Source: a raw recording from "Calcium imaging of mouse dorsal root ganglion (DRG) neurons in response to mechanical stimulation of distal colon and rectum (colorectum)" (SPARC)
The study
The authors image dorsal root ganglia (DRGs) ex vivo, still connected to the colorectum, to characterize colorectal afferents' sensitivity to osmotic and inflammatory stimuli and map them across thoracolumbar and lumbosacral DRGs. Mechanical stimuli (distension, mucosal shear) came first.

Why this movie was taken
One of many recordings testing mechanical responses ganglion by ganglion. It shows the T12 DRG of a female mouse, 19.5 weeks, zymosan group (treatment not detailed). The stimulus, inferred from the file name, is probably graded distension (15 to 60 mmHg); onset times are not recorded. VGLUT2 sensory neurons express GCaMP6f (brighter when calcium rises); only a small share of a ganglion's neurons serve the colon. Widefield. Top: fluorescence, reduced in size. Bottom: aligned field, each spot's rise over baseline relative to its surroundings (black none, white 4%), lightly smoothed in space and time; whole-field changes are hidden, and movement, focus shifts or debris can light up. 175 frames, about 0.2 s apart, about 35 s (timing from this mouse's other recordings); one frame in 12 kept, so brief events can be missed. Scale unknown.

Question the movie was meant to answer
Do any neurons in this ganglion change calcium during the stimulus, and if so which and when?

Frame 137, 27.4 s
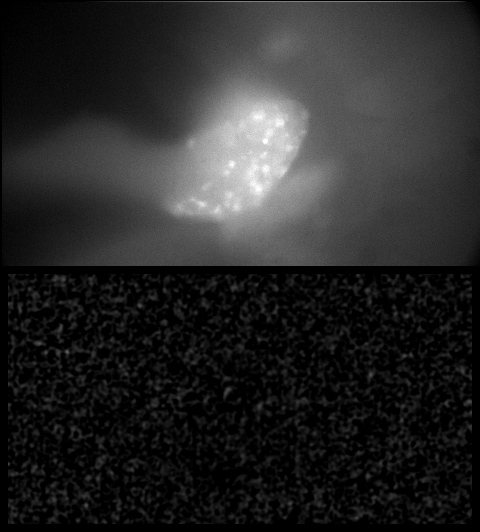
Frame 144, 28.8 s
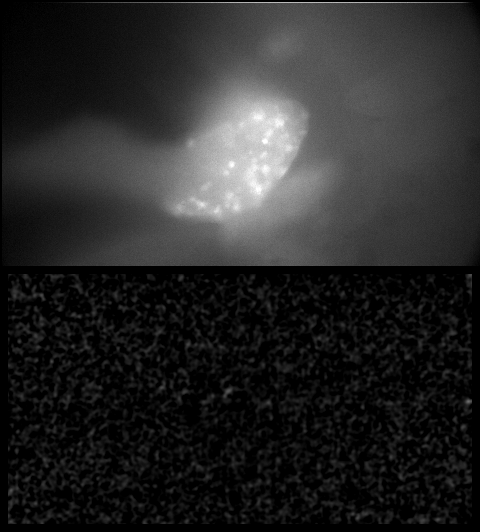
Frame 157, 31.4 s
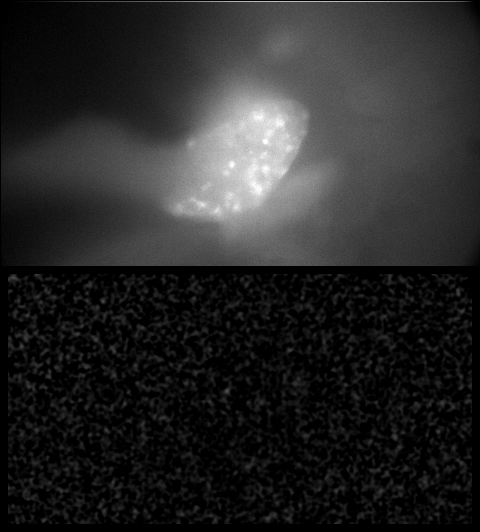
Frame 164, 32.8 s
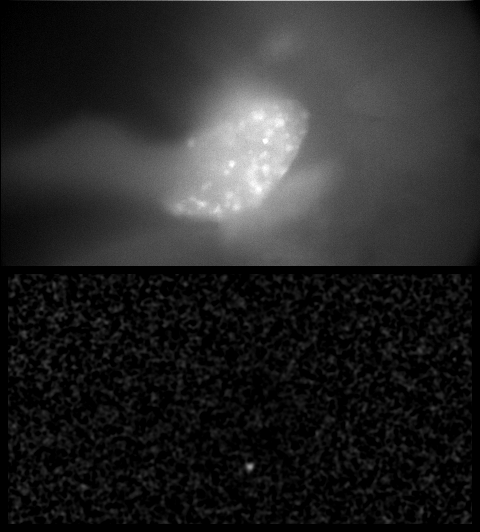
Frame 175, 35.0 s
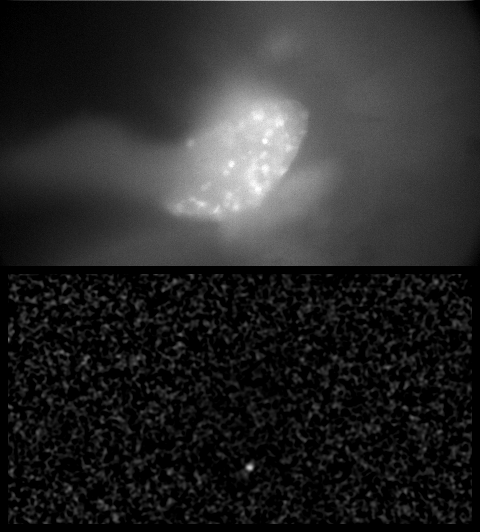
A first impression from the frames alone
One neuron probably takes up calcium in two steps and does not recover before the recording ends. Seen: the spot is absent from the map at 32.0 s, and obvious, filled and fixed at 32.8, 33.0, 34.0 and 35.0 s. The notes put a weak trace at 31.6 to 32.2 s, a jump after 32.2 s to about 3.5%, a plateau, and a second climb to about 4.5% from 34.2 s. No other soma does this. Established: spikes invading a DRG soma open calcium channels, and GCaMP6f then fades over a second or more once firing stops. Inference: a plateau with a second climb fits repeated bursts or maintained firing in one afferent better than a single volley. Slow calcium clearance or release from internal stores could also hold the plateau. The speckle is stronger at the very end, so the last value is less certain than the plateau.

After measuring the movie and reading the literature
One ganglion spot brightens as the recording ends
In one mouse ganglion still connected to the bowel, one cell-sized spot gained calcium signal once, in the last five seconds of one recording, mostly just after the largest bowel-driven tissue movement began to relax; whether that release caused it is untested.

Sensory neurons that serve the bowel sit in ganglia beside the spine, and their calcium rises when they fire. In this recording one cell-sized spot at the lower edge of a T12 ganglion brightens once, in the last five seconds. What could not be tested comes first: no full-rate frames, no valve times, no repeat in the same focal plane and no colon label. A positive control in another mouse's movie failed.

The brightening is real. It is in the fluorescence panel, not only the processed map: +4.4% locally, about sixteen times background variation, beyond all of about 600 control sites. It has the width of a resting soma and a fixed centre. Dropping 11 of 12 frames could hide separate spikes or make a fast rise look like a step; it could not create a rise present in all thirteen final frames. Averaging and map processing cannot explain it, since unregistered, unsmoothed values show it.

The reader's time course is partly right. An abrupt jump at 32.5 s is firm; a weak rise from 30.2 s is marginal. Plateau-then-climb ties with jump-then-ramp, and the last climb coincides with alignment jumps. 'Does not recover' means only that 2.5 s were watched.

Tissue motion suggests when the bowel was stretched: four displacements of about five seconds, matching the published four pressure steps and plain in another mouse. The second one's size is uncertain. On that inferred clock the spot jumps about 1.3 s after the last and largest displacement begins to relax. But only 1 of 4 releases was followed by a rise, and chance alone would give such timing about 15% of the time. So cause is open: linked to stretch or release, or unrelated firing, about equally likely. Bowel afferents can fire irregularly without stimulation.

A fainter rise at 6-10 s, 2.8 px away and probably an overlapping neighbour, was missed.

The late rise is absent in 0 of 2 senses that would help: neither other T12 movie shows it. Both are probably from the second focal plane and one may be the same run, so this neither refutes nor supports it strongly.

Repeated firing in one neuron is the best explanation of the signal: single-spike signals here fade in 1-2 s and summate above 0.5 Hz. That spikes caused it, and that the cell serves the colon, are inferences.

The nearest paper I opened, PMC7991386, shows distension-evoked rises in these ganglia; the text I read describes no post-release response, and figures were unavailable. What is left as new is the timing of one event: a weak lead, not a finding about a class of neurons.

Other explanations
1. Spontaneous or unrelated firing; about 40%, as likely as a stimulus link. For: one event, 0 of 2 repeats, no colon label. Against: only its timing, about 15% by chance.
2. Slow calcium clearance or store release after one brief burst; about 10%. It could hold a plateau; further increase, which would speak against it, is not firmly shown. Untested.
3. Movement or focus change on release; about 5%. For: tissue is returning and alignment flickers at frames 157-167 and 172-173, when the spot rises. Against: one positive spot without paired negative lobe, about 16 times background SD, fixed centre, bright somata unchanged, three earlier releases gave nothing.
4. Debris settling; about 4%. For: no bright resting soma; absent from both other T12 movies' late frames. Against: soma width, stable centre while brightness rises. Tissue moves too little here for a tissue-versus-camera test; disc/ring ratios in the other T12 movies (1.000, 0.996) are slightly above this movie's baseline (0.993) but far below its late value (1.024), and movie order is unknown.
5. Processing artefact of the last frames; about 1%. Map noise is raised only in frame 175 among the late frames (SD 15.7 v 11.0); the spot is in the fluorescence panel.
6. Same cell as the 6-10 s rise: unlikely, centroids differ by 2.8 px.

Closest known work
Nearest: PMC7991386 (opened). Same: rig, mouse line, stimulus, T12-S1 ganglia, distension-evoked somatic GCaMP6f rises with summation above 0.5 Hz. Differs: responses are classified by steps; no onset after release in what I read. What is left as new: only the timing, in 1 event.
PMC6513768 (opened, passages plus Results and Discussion). Same: GCaMP6f responses to 5-s steps, 791 L5-S1 neurons, recovery in 1-2 s, summed signal as a proxy for rate. Differs: lumbosacral; no post-release onset in passages read.
PMC3791392 (opened, passages): maintained stretch gives maintained calcium transients in rectal afferent endings. Differs: endings, during stretch.
PMC5298880 (opened, passages): spontaneous irregular firing in 24 of 28 human rectal nerves; supports rival 1. Differs: human, multiunit.
PMC13254814 (opened by keyword only): bladder afferents, graded distension and drainage; no off-response passage among keyword hits.
PMC4220011, PMC6971316: search results only, not opened.

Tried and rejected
Single smooth rise: rejected by BIC; step plus ramp ties with three steps. Early 6-10 s rise as the same cell: rejected by centroid. Motion from unwrapped residuals alone: unreliable, replaced by padding plus residual. Proving Lyr1_2 and Lyr2_2_(1) simultaneous: slow motion agrees (dx r 0.70, edge r 0.93), but fast residuals (r about 0.2 or less) and brightness changes (r 0.095) do not support or settle it. Positive control for my raw-panel measurement in 20200924: FAILED twice (coordinates did not reproduce cells visible in that map; then undefined values), so no negative from that movie is used. The main spot itself, found in both map and raw panel, shows only that the measurement detects a 3-4% rise. Search for post-release cells in 20200825 and 20201009: candidate late rises, motion-prone, not counted. Literature: four searches for off-response or after-discharge and three general ones gave no direct match.

